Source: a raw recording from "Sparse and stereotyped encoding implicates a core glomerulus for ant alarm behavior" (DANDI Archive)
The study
The authors image odour-evoked calcium in the antennal lobe, the brain's first smell centre, of living transgenic Ooceraea biroi. They ask how alarm pheromones are represented across its glomeruli and how alike this is between individuals.

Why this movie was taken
It is one of many recordings in which an ant receives an alarm pheromone, a general odorant or paraffin oil (negative control). Here a worker, 91-98 days into adulthood, receives 12% 4-methyl-3-heptanone, an alarm pheromone, from 2.3 to 7.3 s. GCaMP6s in olfactory sensory neuron axons brightens as calcium rises. Right antennal lobe; up is lateral, right is anterior, though the picture may be rotated or mirrored. Left: fluorescence, dim planes brightened. Right: largest dF/F among planes against the first two volumes, black (0% or less) to white (+197%); falls are not shown. Both are maximum projections of 8 of 33 planes, 15 µm apart (35-140 µm deep), so depths overlap. Sideways movement was corrected plane by plane; movement or depth drift can still cause speckle, patches or bright edges at right. 40 volumes, about 1.2 s apart, 0 to 47.18 s; 0.385 µm per pixel.

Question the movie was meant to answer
Does fluorescence in the antennal lobe change around the pheromone pulse, and if so where, when and for how long?

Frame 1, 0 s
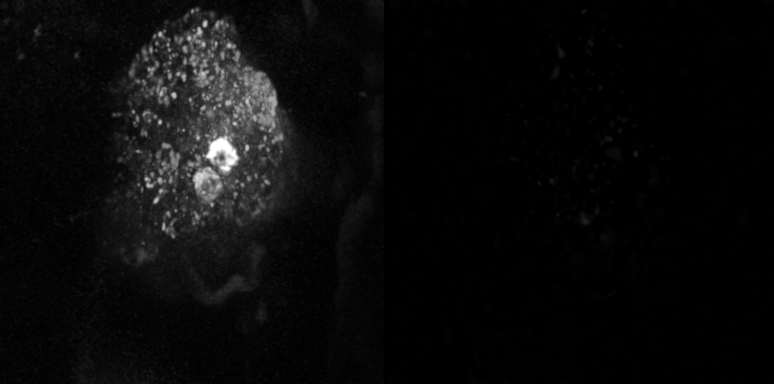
The olfactory sensory neurons of this worker's antenna send their axons into the antennal lobe, where they end in glomeruli, small knots of synapse-rich neuropil. In insects generally, neurons with the same odorant receptor tend to converge on the same glomerulus, so an odour's identity becomes a spatial pattern of active glomeruli; clonal raider ants have about 500. When odorant opens the receptor channels in the antenna, spikes travel to the axon terminals, calcium enters and drives transmitter release onto projection neurons and local interneurons. GCaMP6s reports that presynaptic calcium, lagging the spikes and fading over a second or more. The experiment asks which sensory inputs the alarm pheromone 4-methyl-3-heptanone recruits, and for how long.

The odour is still 2.3 s away, so the axons are at rest. Their resting GCaMP6s fluorescence outlines the lobe as many fine puncta, probably terminals and varicosities, plus a few larger rounded areas that are probably glomeruli. One ring-like structure is far brighter than its neighbours, which could mean dense innervation, strong expression or high resting calcium. The dF/F map is almost empty, with only faint specks; because this volume helps define the baseline, that is expected and does not prove silence.

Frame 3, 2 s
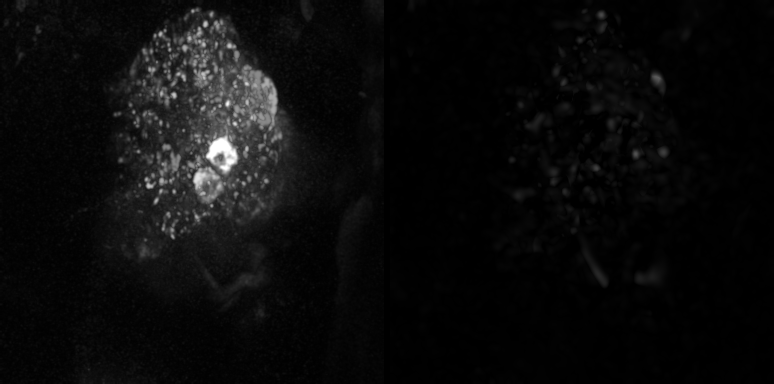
The antennal lobe shows no clear odour response yet, although this volume falls right around the start of the pulse at 2.3 s. The odorant still has to reach the antenna and open receptor channels, and calcium must then build up in the terminals before GCaMP6s brightens, so little signal is expected this early.

The dF/F map does gain weak, scattered spots and one patch at the lobe's edge, but no glomerulus brightens as a whole, and the very bright ring and its rounded neighbour keep their resting fluorescence. This is also the first volume outside the baseline, so some extra mismatch is expected. The strand-like tissue beside the lobe changes shape from volume to volume and leaves streaks in the map, so the brain is probably moving slightly, perhaps with muscle contraction. Small spontaneous calcium events in some axons remain possible. A real response should fill a glomerulus and persist over successive volumes.

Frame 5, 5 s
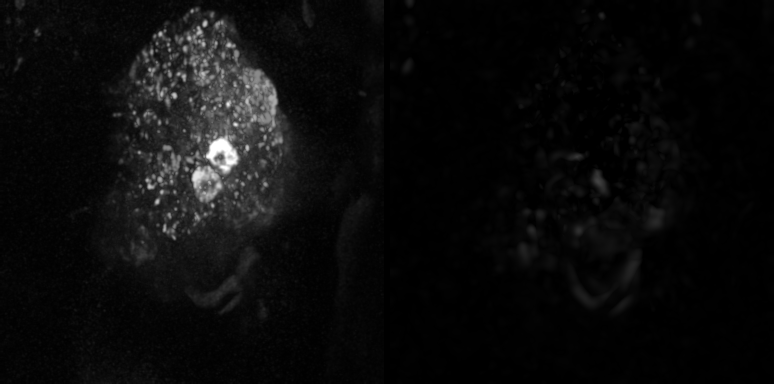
The sensory axons are probably giving their first, still weak, sign of an odour response at 5 s, about 2.5 s after the pheromone valve opened. A faint patch appears at the border of the bright ring's rounded neighbour, a place that was quiet at 4 s, with local dF/F reaching roughly 50%. GCaMP6s usually rises within a few hundred milliseconds of strong firing, so the delay points to odorant reaching the antenna late or to slowly growing drive. In related work with this preparation, responses were typically not detected in the first five volumes (PMC11265976), which favours a delay in odour delivery.

One volume cannot settle it: the strands change shape at the same moment, so a small shift in the brain could add to the patch, and persistence in later volumes would support calcium. Other faint patches along the end of the lobe nearest the strand-like tissue are less trustworthy. The weak spots seen around pulse onset, including the patch at the lobe's edge, last through 4 s and then fade rather than grow, which argues against odour drive there. Most of the lobe stays quiet.

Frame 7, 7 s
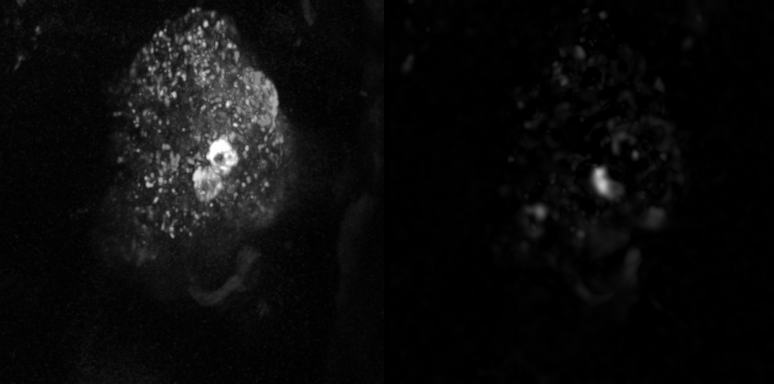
The sensory axons of one small region now show a probable odour response: calcium is building in terminals at the border of the bright ring's rounded neighbour. The faint patch seen there at 5 s strengthens at 6 s and again at 7 s into a compact crescent, its peak dF/F climbing from about 50% to 120% and then 150%, while raw fluorescence rises on that side of the neighbour. The strands change shape and partly change back meanwhile, so movement alone explains this steady growth poorly. In a second recording from this ant with the same pheromone, a crescent of the same shape rises at the same place between 5 and 7 s, which strongly favours odour-driven calcium. The crescent could be part of that glomerulus or another one overlapping it in depth.

Two weaker inputs probably join it. A partly ring-shaped patch near the lobe's edge persists and strengthens, and a faint hook emerges on the opposite side of the bright ring from 6 s; both also appear in the second recording. The patch at the opposite edge dips and returns with the strands, so it is less trustworthy. Most of the lobe stays quiet, suggesting sparse input. Sites in other ants also rise from about 5 to 6 s, so late odour arrival is the likeliest reason for the lag.

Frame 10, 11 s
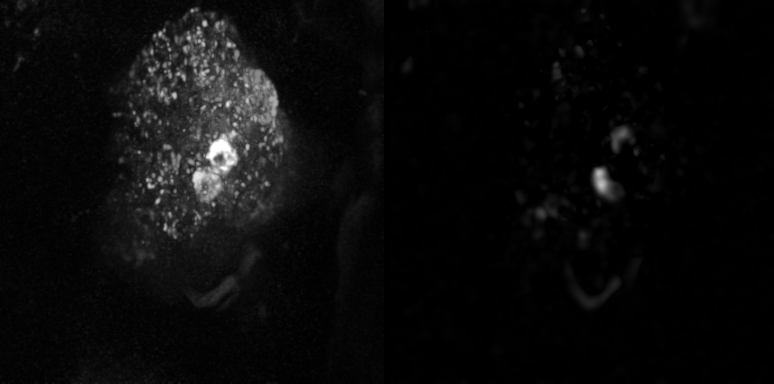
The sensory axons feeding the crescent beside the bright ring's rounded neighbour keep their calcium high almost 4 s after the pulse ended at 7.3 s. The crescent plateaus from 8 to 10 s and loses about a fifth of its strength by 11 s. GCaMP6s decay alone would probably have dimmed it more, so these neurons are probably still firing, perhaps because pheromone lingers around the antenna or unbinds slowly from its receptors. In fruit flies, too, some receptor-neuron axons keep calcium raised after a sharply ending odour (PMC5960692).

A second input is now clearly recruited: the hooked patch on the opposite side of the bright ring, faint at 6 to 7 s, strengthens to 11 s. Weaker drive or slower receptor kinetics could explain its lag. By 11 s many faint patches elsewhere have faded although the strands still change shape, so both signals look more like calcium than movement. The partly ring-shaped patch near the lobe's edge holds from 7 to 10 s, then loses nearly half its strength by 11 s. Its return at the same place in a second recording from this ant suggests a third recruited glomerulus with a weaker response, rather than an artefact.

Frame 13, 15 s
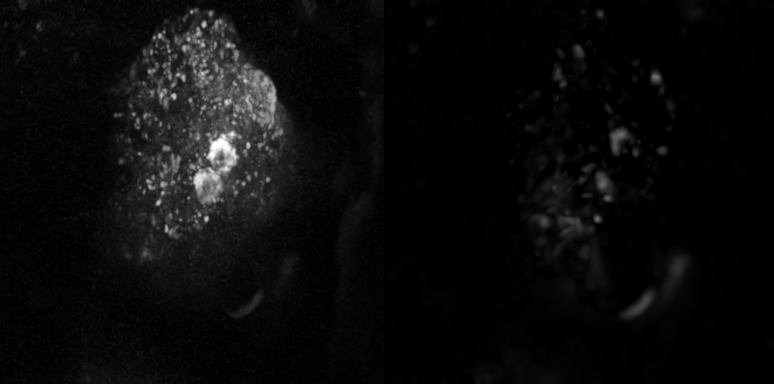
The sensory axons at the crescent hold their calcium raised until about 13 s, almost 6 s after the pulse ended, but the apparent fall at 15 s probably isn't a clean end to firing. Within one volume the crescent loses more than half its strength and shrinks to a small oval. That is abrupt after a plateau, because GCaMP6s usually fades over a second or more. At the same moment the strands jump, specks and streaks spread across the nearby lobe, and the bright ring's neighbour looks rounder and more evenly bright in raw fluorescence. The brain therefore probably shifted, perhaps in depth, changing which part of that glomerulus was sampled. In a second recording from this ant without a jump at this time, the crescent is still near its peak at 15 s, so the axons here may well have stayed active.

The hooked patch across the ring keeps its shape and strength through the shift, making it the steadier sign of prolonged input in this movie. The newly appearing patches are probably movement, not newly recruited glomeruli.

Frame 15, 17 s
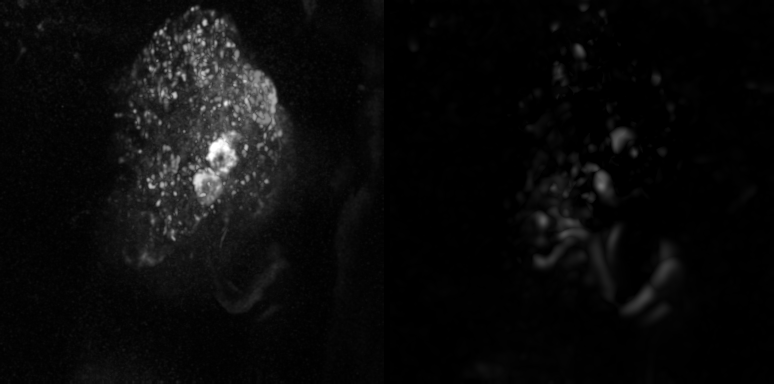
The sensory axons at the crescent's site and at the hooked patch probably still hold raised calcium almost 10 s after the pulse ended. The small oval left from the crescent at 15 s brightens again at 16 s and dims only partly at 17 s, without returning to its earlier extent. This partial rebound supports the reading that the drop at 15 s came largely from a shift in the tissue rather than from the axons falling silent. The hooked patch across the bright ring keeps its place and reaches its strongest clear signal at 16 s, then falls by about a third at 17 s, back to roughly its level at 15 s. Both sites rise and fall together over these volumes, as small movements of the tissue would make them do, so the 16 s maximum need not be a burst of firing. Lingering pheromone or slow calcium clearance could sustain both, but displacement from the baseline position probably distorts their strength.

The strands reshape in every volume, and curved streaks now reach the lobe's nearby end as fibre-like tissue appears there in raw fluorescence. Signal in that area therefore probably reflects movement, not newly recruited glomeruli. Most of the lobe still shows no sustained response.

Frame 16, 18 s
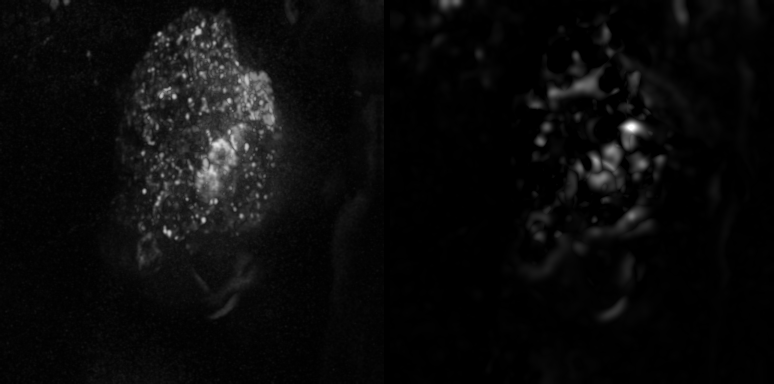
The ant's brain has probably moved abruptly, most likely in depth, so this volume says little about what the sensory axons are doing almost 11 s after the pulse ended. Within one volume the bright ring dims and blurs into its rounded neighbour, the puncta rearrange across the lobe, its outline changes and the strands take a new shape. Patches in the dF/F map appear together around both glomeruli, along the lobe and even outside it. Odour input would not be expected to rearrange anatomy or brighten tissue beyond the lobe.

The strongest spot lies beside the hooked patch's former place, so a calcium rise there is possible but cannot be separated from a different slice of tissue. The crescent's oval and the hook are no longer recognisable, which does not show that their axons fell silent. Muscle contraction or gut movement may have pushed the brain; because the strands were already moving before the pulse, this need not be an alarm reaction. If the tissue returns, the two sites can be judged again.

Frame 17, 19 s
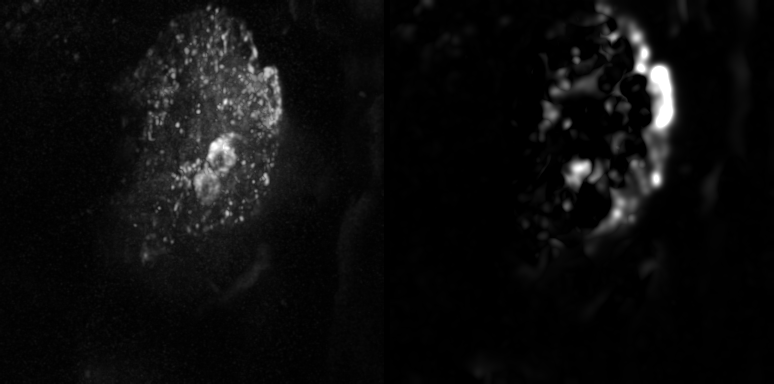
The ant's brain is probably still moving, and the strongest dF/F signal of the movie so far is best read as displaced tissue rather than a burst of sensory input almost 12 s after the pulse ended. The signal forms a nearly continuous rim along one flank of the lobe, with quiet gaps just inside it, and follows the boundary rather than filling a glomerulus. Axons pushed into space that was dark at baseline would give a huge ratio without any calcium change.

The bright ring and its neighbour become distinct again in nearly the same places, while puncta on the far side thin out and the strands fade. The lobe has therefore probably tilted, deformed or shifted in depth, not returned to rest. The strongest spot at 18 s vanishes within one volume, faster than GCaMP6s usually fades, so it was probably movement too. A patch beside the neighbour overlies newly prominent puncta; calcium there remains possible but cannot be separated from displacement.

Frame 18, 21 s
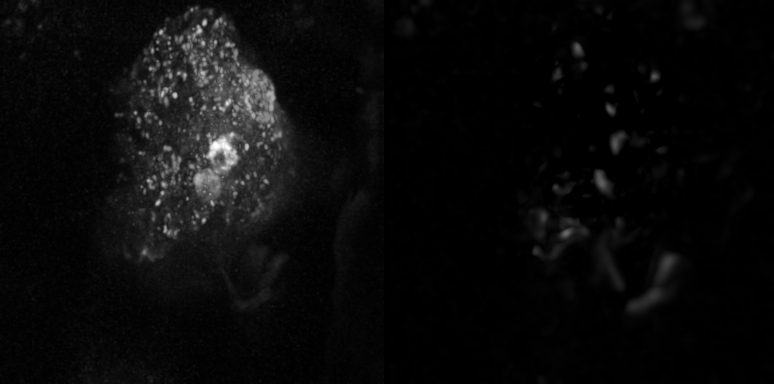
The ant's brain has sprung back for now, and the two sites that looked odour-driven before the jolt are probably visible again, more than 13 s after the pulse ended. The lobe regains its broad, dense field of puncta and its rounded outline, while the bright rim vanishes within one volume. That is too fast for GCaMP6s decay, so it supports displacement rather than a burst of sensory input. The patch beside the neighbour at 19 s also disappears, so it was probably movement too.

What remains includes an elongated patch at the border of the bright ring's rounded neighbour and a hooked patch across the ring, close to where the crescent and hook lay. Their reappearance favours lasting calcium in these sensory axons, through lingering pheromone or slow clearance; in a second recording from this ant, the same two sites are still clearly raised at 21 s. The return is incomplete, however. The ring and its neighbour are almost a fifth dimmer than at rest in raw fluorescence, whereas the large rounded area is back to normal, and the strands have a new shape. A residual depth offset at the margins of these very bright glomeruli could therefore still contribute to both patches.

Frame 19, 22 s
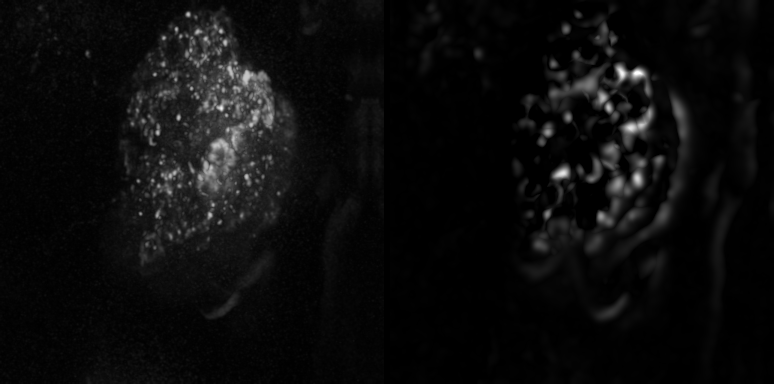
The ant's brain has probably been displaced again, so the quiet at 21 s was a pause between movements. Within one volume the bright ring dims and merges with its rounded neighbour, much as at 18 s, while the puncta rearrange and the large rounded area near the lobe's edge breaks into a lumpier outline. Sensory input can brighten axons, but it would not reshape anatomy like this.

The dF/F map fits that reading: patches spring up across the lobe, many curved around dark gaps, and long arcs follow its flank and extend beyond it. The recurrence suggests bouts of muscle contraction or gut movement, though two jolts cannot establish a rhythm or link them to alarm. In another recording from this ant the lobe is displaced just before and around pulse onset, too early to be a reaction to that pulse.

Almost 15 s after the pulse, the hook and the elongated patch from the crescent's site can no longer be identified. A curved patch lies near the two glomeruli, but calcium there cannot be separated from the tissue shift.

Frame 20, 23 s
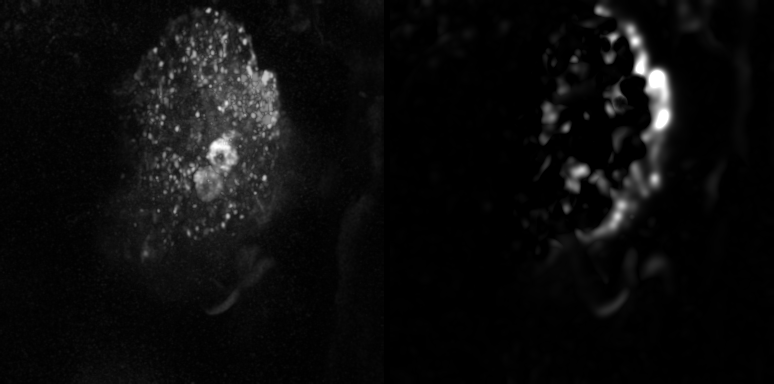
The ant's brain is probably still being displaced, and the sensory axons' response cannot be read almost 16 s after the pulse ended. The bright rim seen at 19 s returns along the same flank of the lobe, from nothing comparable one volume earlier. It again follows the outer boundary, with quiet gaps inside it, as expected if fluorescent axons move into space that was dark at baseline. A burst of odour input would be more likely to fill glomeruli.

The order also repeats: the bright ring and its rounded neighbour merge, then separate sharply in the next volume as the rim appears. Two similar sequences about 4 s apart suggest the tissue is pushed along a similar path each time, perhaps by muscle or gut contractions, although this is too few to prove a rhythm.

A patch beside the neighbour accompanies the rim, as it did at 19 s, which favours displacement there. The hook is not recognisable, but its axons need not be silent.

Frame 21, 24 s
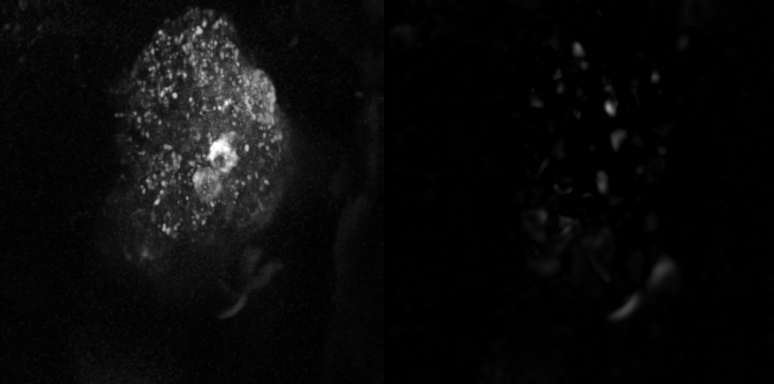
The ant's brain has sprung back close to its baseline position, so the sensory axons can be judged again, almost 17 s after the pulse ended. The lobe regains its broad field of puncta and the rounded area at its edge, while the bright rim disappears within one volume, too fast for GCaMP6s decay and consistent with displacement. Two bouts have now run through the same order of merging, rim and return, which strengthens the case for a repeated push by muscle or gut, though two cycles still cannot establish a rhythm.

An oval patch at the border of the bright ring's rounded neighbour and a compact patch across the ring reappear near the former crescent and hook. Both are modest, and a returning brain could recreate the same small offset, so lasting calcium is possible but unproven. A stronger spot farther along the lobe lies among dense puncta and is probably residual mismatch. The strands have not returned to baseline.

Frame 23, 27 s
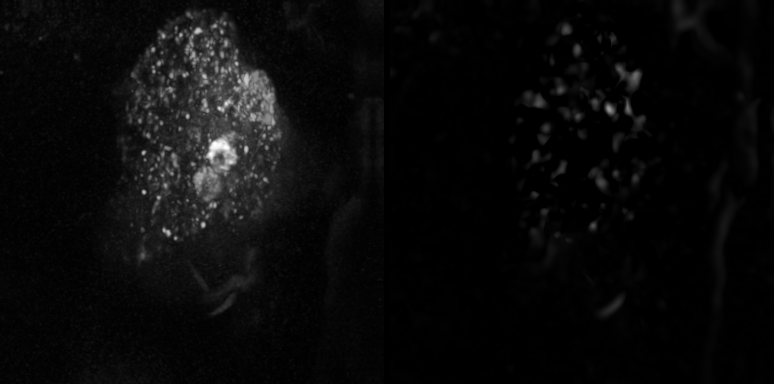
The ant's brain stays fairly still for one volume and then probably shifts again, so the sensory axons' response is readable at 25 s but uncertain at 27 s, almost 20 s after the pulse ended. At 25 s the oval beside the bright ring's rounded neighbour and the patch across the ring persist while the strands' strong signal almost vanishes, so the two sites do not simply follow the strands. Lasting calcium or a stable offset could explain them; a second recording from this ant keeps both sites raised at this time, which favours some calcium.

By 27 s small patches spring up across the whole lobe as the puncta rearrange, and bands of tissue outside it also brighten. Late recruitment of many glomeruli would not brighten that tissue, so a depth shift is likelier. Unlike at 18 and 22 s, the ring and neighbour stay distinct, suggesting a smaller or different displacement. The oval remains among new patches, while the one across the ring weakens. The stronger spot farther along the lobe persists throughout, but it first appeared between the two large jolts, so axons left in a new position remain its simplest explanation.

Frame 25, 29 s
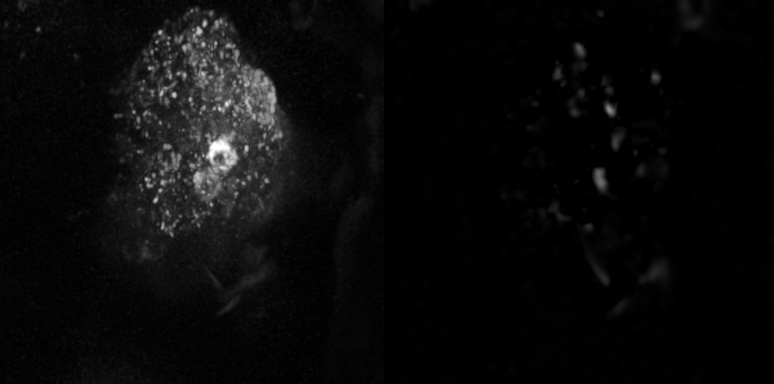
The ant's brain settles back over two volumes, leaving mainly the oval, the patch across the ring and the stronger spot in the dF/F map, almost 22 s after the pulse ended. Most of the small patches scattered across the lobe at 27 s fade through 28 and 29 s, and the long band of tissue outside it disappears by 29 s, which supports a brief shift rather than late recruitment of many glomeruli. No bright rim follows, so this bout does not repeat the earlier sequence and weakens the idea of one stereotyped push.

The oval beside the bright ring's rounded neighbour and the patch across the ring keep their places while the strands keep reshaping. Such stable positions fit lasting calcium in these axons, through lingering pheromone or slow clearance. However, the oval doubles in strength as the tissue settles, which is unexpected of a response simply decaying, so a reproducible offset from baseline probably contributes. The spot farther along the lobe is equally stable, but having appeared with the jolts it is more probably displaced tissue.

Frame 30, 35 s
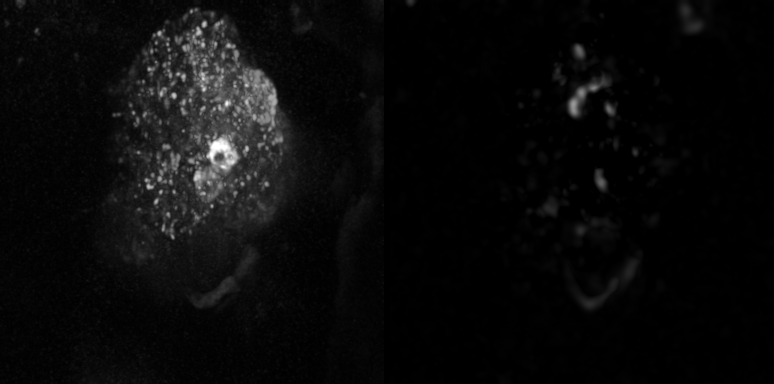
A group of sensory axons on the far side of the bright ring from the strands, level with the large rounded area, may now be raising calcium, almost 26 s after the pulse ended. A faint curved patch there from 29 to 31 s strengthens sharply at 33 s into an arc, peaks around 34 s and is only slightly weaker at 35 s, and raw fluorescence along its thinner limb rises by about a tenth as it appears. The ring, its neighbour, the puncta and even the strands change little in that volume, unlike in the earlier jolts, so calcium is more plausible here than displacement. The arc could be part of one glomerulus, several neighbours or a run of axons. So late an onset suggests spontaneous firing or a new stimulus reaching the antenna more than a direct response to the pulse, and no such arc builds and lasts in a second recording from this ant with the same pheromone. A small local depth shift remains possible.

The sites still visible at 29 s now diverge: the patch across the ring nearly disappears and the spot farther along fades, while the oval dims until 31 s and then recovers. One lasting decay of odour-driven calcium therefore does not explain all three. The strands reshape again at 35 s without altering the arc.

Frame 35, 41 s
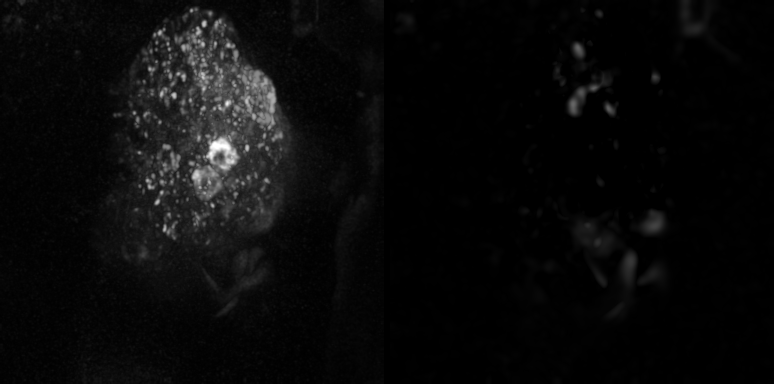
The group of sensory axons at the late arc probably still holds raised calcium at 41 s, almost 34 s after the pulse ended. The arc largely loses its thinner limb and dims to roughly half over about 7 s, leaving a compact patch. From 38 to 40 s the strands' signal nearly disappears, so that tissue is probably close to its baseline position, yet the patch stays. Slow decay over many seconds would need continued firing or slow calcium clearance, because GCaMP6s alone should fade faster; a lasting local deformation is the main alternative. The spot beside it, present since the jolts, brightens until about 39 s and then fades, but it may only mark displaced axons.

The oval beside the bright ring's neighbour shrinks to almost nothing by 39 s, with only a weak return at 40 s. Its loss as the strands quieten fits either the end of a calcium signal or the removal of an offset. The neighbour itself remains about a quarter dimmer than at rest in raw fluorescence, so bleaching, a small depth offset or lower resting calcium still separates it from baseline and could hide a weak response. At 41 s the strands reshape and broad patches appear at the nearby end of the lobe, probably another local movement.

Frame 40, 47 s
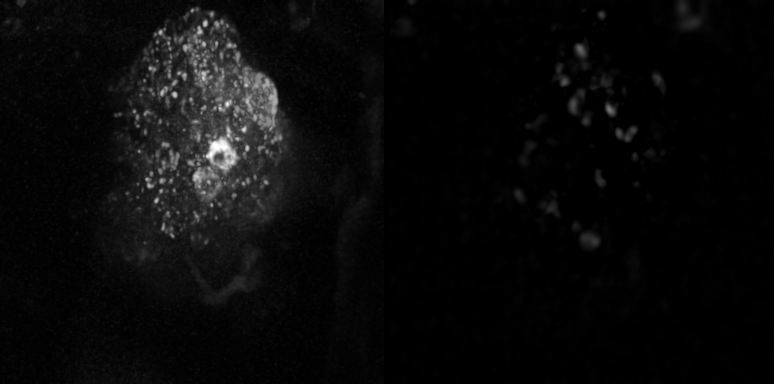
The axons at the late arc's remaining patch may still hold slightly raised calcium almost 40 s after the pulse ended, though a lasting local displacement could look the same; the patch has dimmed to about a quarter of its strength at 34 s. It and the older spot beside it keep their places while the strands switch shape repeatedly. The broad patches at the lobe's nearby end instead fade at 45 s, return at 46 s and vanish at 47 s with the strands, which supports movement there. A small rounded spot there outlasts them, so it may be separate.

At 47 s, small patches appear across the lobe, including near the former crescent and hook. Their joint return within one volume suggests a slight shift, as at 27 s, more than renewed odour input, and shows that weak late signal at those sites can come from position alone. With no later volume, persistence cannot be tested. Overall, the movie supports a sparse odour response: a crescent that builds late in the pulse and peaks near 8 to 10 s, and a hook that follows. Both recur in a second recording from this ant, but movement leaves their duration here uncertain.

